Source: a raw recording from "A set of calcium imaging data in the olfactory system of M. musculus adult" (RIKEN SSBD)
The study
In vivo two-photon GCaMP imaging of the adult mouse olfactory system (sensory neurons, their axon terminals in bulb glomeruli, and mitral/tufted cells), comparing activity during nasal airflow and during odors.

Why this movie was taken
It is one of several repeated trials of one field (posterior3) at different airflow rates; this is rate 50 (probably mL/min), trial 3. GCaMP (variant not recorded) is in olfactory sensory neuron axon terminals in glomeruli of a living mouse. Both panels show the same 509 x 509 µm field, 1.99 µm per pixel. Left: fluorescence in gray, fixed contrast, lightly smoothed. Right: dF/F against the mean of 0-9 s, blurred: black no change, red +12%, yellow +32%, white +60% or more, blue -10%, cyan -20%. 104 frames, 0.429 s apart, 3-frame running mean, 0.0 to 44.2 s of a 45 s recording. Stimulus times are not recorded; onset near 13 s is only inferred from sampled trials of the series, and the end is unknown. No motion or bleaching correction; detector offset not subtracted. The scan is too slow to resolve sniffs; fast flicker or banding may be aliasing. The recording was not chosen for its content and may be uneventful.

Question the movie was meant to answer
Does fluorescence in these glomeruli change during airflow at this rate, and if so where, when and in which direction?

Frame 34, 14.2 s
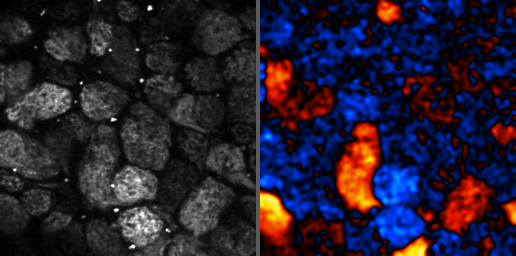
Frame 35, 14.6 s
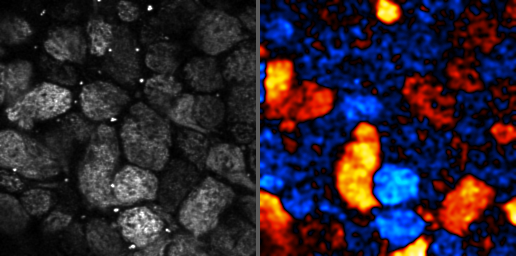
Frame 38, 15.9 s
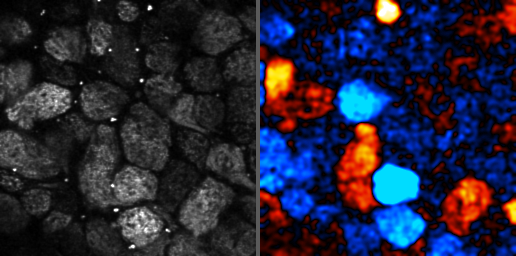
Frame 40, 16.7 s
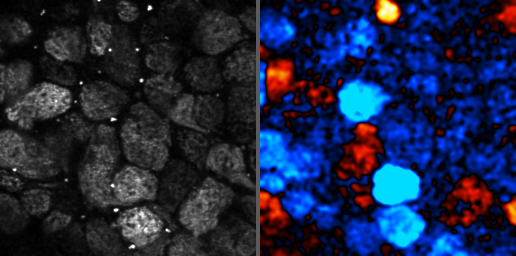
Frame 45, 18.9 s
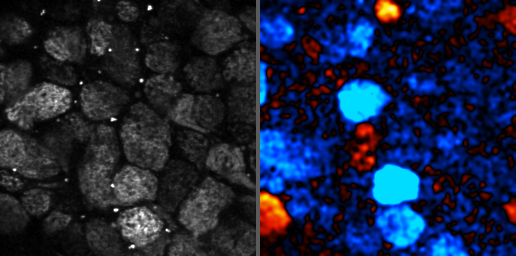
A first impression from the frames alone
Deep, sharply bounded loss of resting calcium signal, quick to develop but slow to recover. Seen: the upper bright glomerulus goes from about 7% below baseline at 13.7 s to about 28% at 15.9 s and 31-34% on a flat plateau until about 24 s. It then needs about 3 s to half recover and until about 32 s to come within 5%. The one above the elongated glomerulus starts later and reaches about 26%. Values beyond 20% are estimates, because the display saturates. Established: OSNs fire spontaneously, and GCaMP commonly decays over about 1-2 s. Inference: the fall is about as fast as the indicator allows if tonic firing stops abruptly. The recovery is slower than a GCaMP rise, so it probably reports a slow process such as refilling of receptor-driven tonic firing or GABA-B offset. The lower bright glomerulus recovers within about 3 s, so the slow step is not common to all axons.

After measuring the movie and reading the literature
Some resting smell inputs dim, then recover slowly
When air is blown through a mouse's nose, two clusters of smell-nerve endings lose about a quarter to a third of their resting calcium glow and, in all four gentle-airflow repeats of one field, take roughly two to three times longer to regain it than to lose it.

Olfactory sensory neurons fire without odor, so their axon endings hold some resting calcium. The question was whether airflow removes it from certain glomeruli quickly and gives it back slowly.

What could not be tested comes first. There is no calcium-insensitive channel, no drug, no airflow trace and no known GCaMP variant, and all six movies show one field. Cause is therefore inferred.

The dimming is real. In the upper bright glomerulus and the one above the elongated glomerulus, gray-panel signal falls 39% and 37%, corresponding to about 30% and 23% raw dF/F, near the reader's estimates. Both dim in six of six movies. The dip stops within pixels of the glomerular edge, sampled drift is at most 0.35 pixel, and texture persists (r 0.97 here, 0.87 at worst). The small fall before 13.7 s is largely a wider sag.

At rate 50, in four repeats, the upper glomerulus falls with a time constant of 1.6±0.4 s and recovers with 4.5±0.7 s; the other gives 1.6±0.4 and 3.3±0.9 s. A simulated symmetric step gave ratios of only 0.65-1.56, so the three-frame mean does not create this. Recovery is slower than fall in six of six movies for the upper glomerulus, though weakly at rate 300, and in five of six for the second, which inverts at rate 300 unless a reference glomerulus is divided out. The lower bright glomerulus recovers faster than the upper in six of six, but has no consistent asymmetry of its own.

The reader's slow recovery process is not required. One symmetric calcium change read by a steep indicator fits the upper glomerulus about as well and the second better. Yet one such process shared by four glomeruli fits worse than glomerulus-specific constants in five of six movies, two only weakly; the sixth favours sharing. So the glomeruli probably differ in kinetics, whether through receptor, nerve ending, clearing of air or indicator level. The claim that the fall is as fast as the indicator allows is also unproven: it slows to 2.9 s at rate 300. Receptor refilling and GABA-B offset remain guesses.

Loss of tonic calcium is the best explanation (about 85%); a biological recovery step slower than the fall is about 30%.

The nearest paper opened reports inhibitory responses in sensory-neuron glomeruli to odors; another ties basal activity to sensory firing and airflow. What remains is a comparison of fall and recovery in a single field. Iwata et al. 2017, whose Fig 1D these trials probably underlie, and Inagaki et al. 2020 could not be read.

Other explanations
1. Indicator nonlinearity as the main cause of the asymmetry. For: a check. Against it as a single process common to all axons: checks (Lw tau_off 1.9 s even when its rate-300 dip reaches about 27%); 50_4 goes the other way, and different GCaMP expression or buffering per glomerulus could rescue it. About 45%.
2. Residual airflow or a trace odor clearing slowly, with receptors of different sensitivity. For: the top excited glomerulus also takes seconds to decline. Against: Lw recovers promptly in most trials. About 25% as a contributor; my earlier statement that LM recovers promptly was too strong (tau_off 1.6-4.0 s).
3. Presynaptic GABA-B/D2 inhibition. For: a known way to lower terminal calcium; A lags U in 6 of 6. Against: A's dip is shallower at rate 300, when many glomeruli are more excited. About 15-20%; not testable here.
4. Hemodynamic or pH change. Against: sharp glomerular borders, neighbours rising. No insensitive channel, so about 5%.
5. Focus or motion. Against: sampled drift at most 0.35 px, texture kept (r 0.87-0.97). About 2%.
6. Processing. The 3-frame mean blurs but is modelled; a simulated symmetric step gave ratios 0.65-1.56. Gamma, clipping (0.7% of U, 0% of A pixels) and offset alter depth more than time constants. Colour saturation makes the colour plateau look flatter, so gray was used. Under 3% for U and A at rate 50; U at rate 300 raw (1.5-1.7) is near the edge of that null.
7. Bleaching: recovery in every movie; under 1%.

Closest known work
Nearest opened: PMC7335155 (keyword passages). OMP-GCaMP3 imaging of OSN axons and somata. Same: inhibitory responses in OSN glomeruli; names GABA-B/D2 as an alternative. Differs: odors, not airflow; no recovery kinetics in the passages read. What is left as new: a fall-versus-recovery comparison of airflow-evoked dips across glomeruli, n = one field.
PMC13116878 (opened, passages): basal glomerular activity depends on OSN firing and nasal airflow. Same: tonic calcium that can be lost. Differs: Twitch-2B in mixed cells, minutes to hours, airflow removed rather than added; says airflow responses occur in about 50% of glomeruli, citing Iwata 2017 among others.
Inagaki, Iwata, Iwamoto & Imai 2020, Cell Reports, 'Widespread inhibition, antagonism, and synergy...' (not opened; title): probably the closest, by title.
PMC7378796 (opened, passages): OSN terminals lock to sniffing; no dip or recovery in the passages read.
PMC6597857 (opened, passages): clean-air suppression in mitral/tufted cells, not OSNs.
PMC12506969 and PMC9352350 (opened, passages): no matching result in those passages.
PMC5676773 (abstract only): Drosophila odor-evoked OSN inhibition.

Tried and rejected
Smoothing as the source of asymmetry: rejected for U and A means at rate 50 by a symmetric simulation. Motion, focus, clipping, bleaching: rejected. A single shared calcium constant and cooperativity: disfavoured in 5 of 6 movies, favoured in 50_4. Free-slope fits of TL and BR hit bounds and were not used. A's rate-300 tau_on hit its bound (8 s), so A was not compared there by tau. The first rate-300 masks were off by 4.35 px; aligned masks give the same conclusion. PMC6596515 and PMC7444732 were not in the open collection.

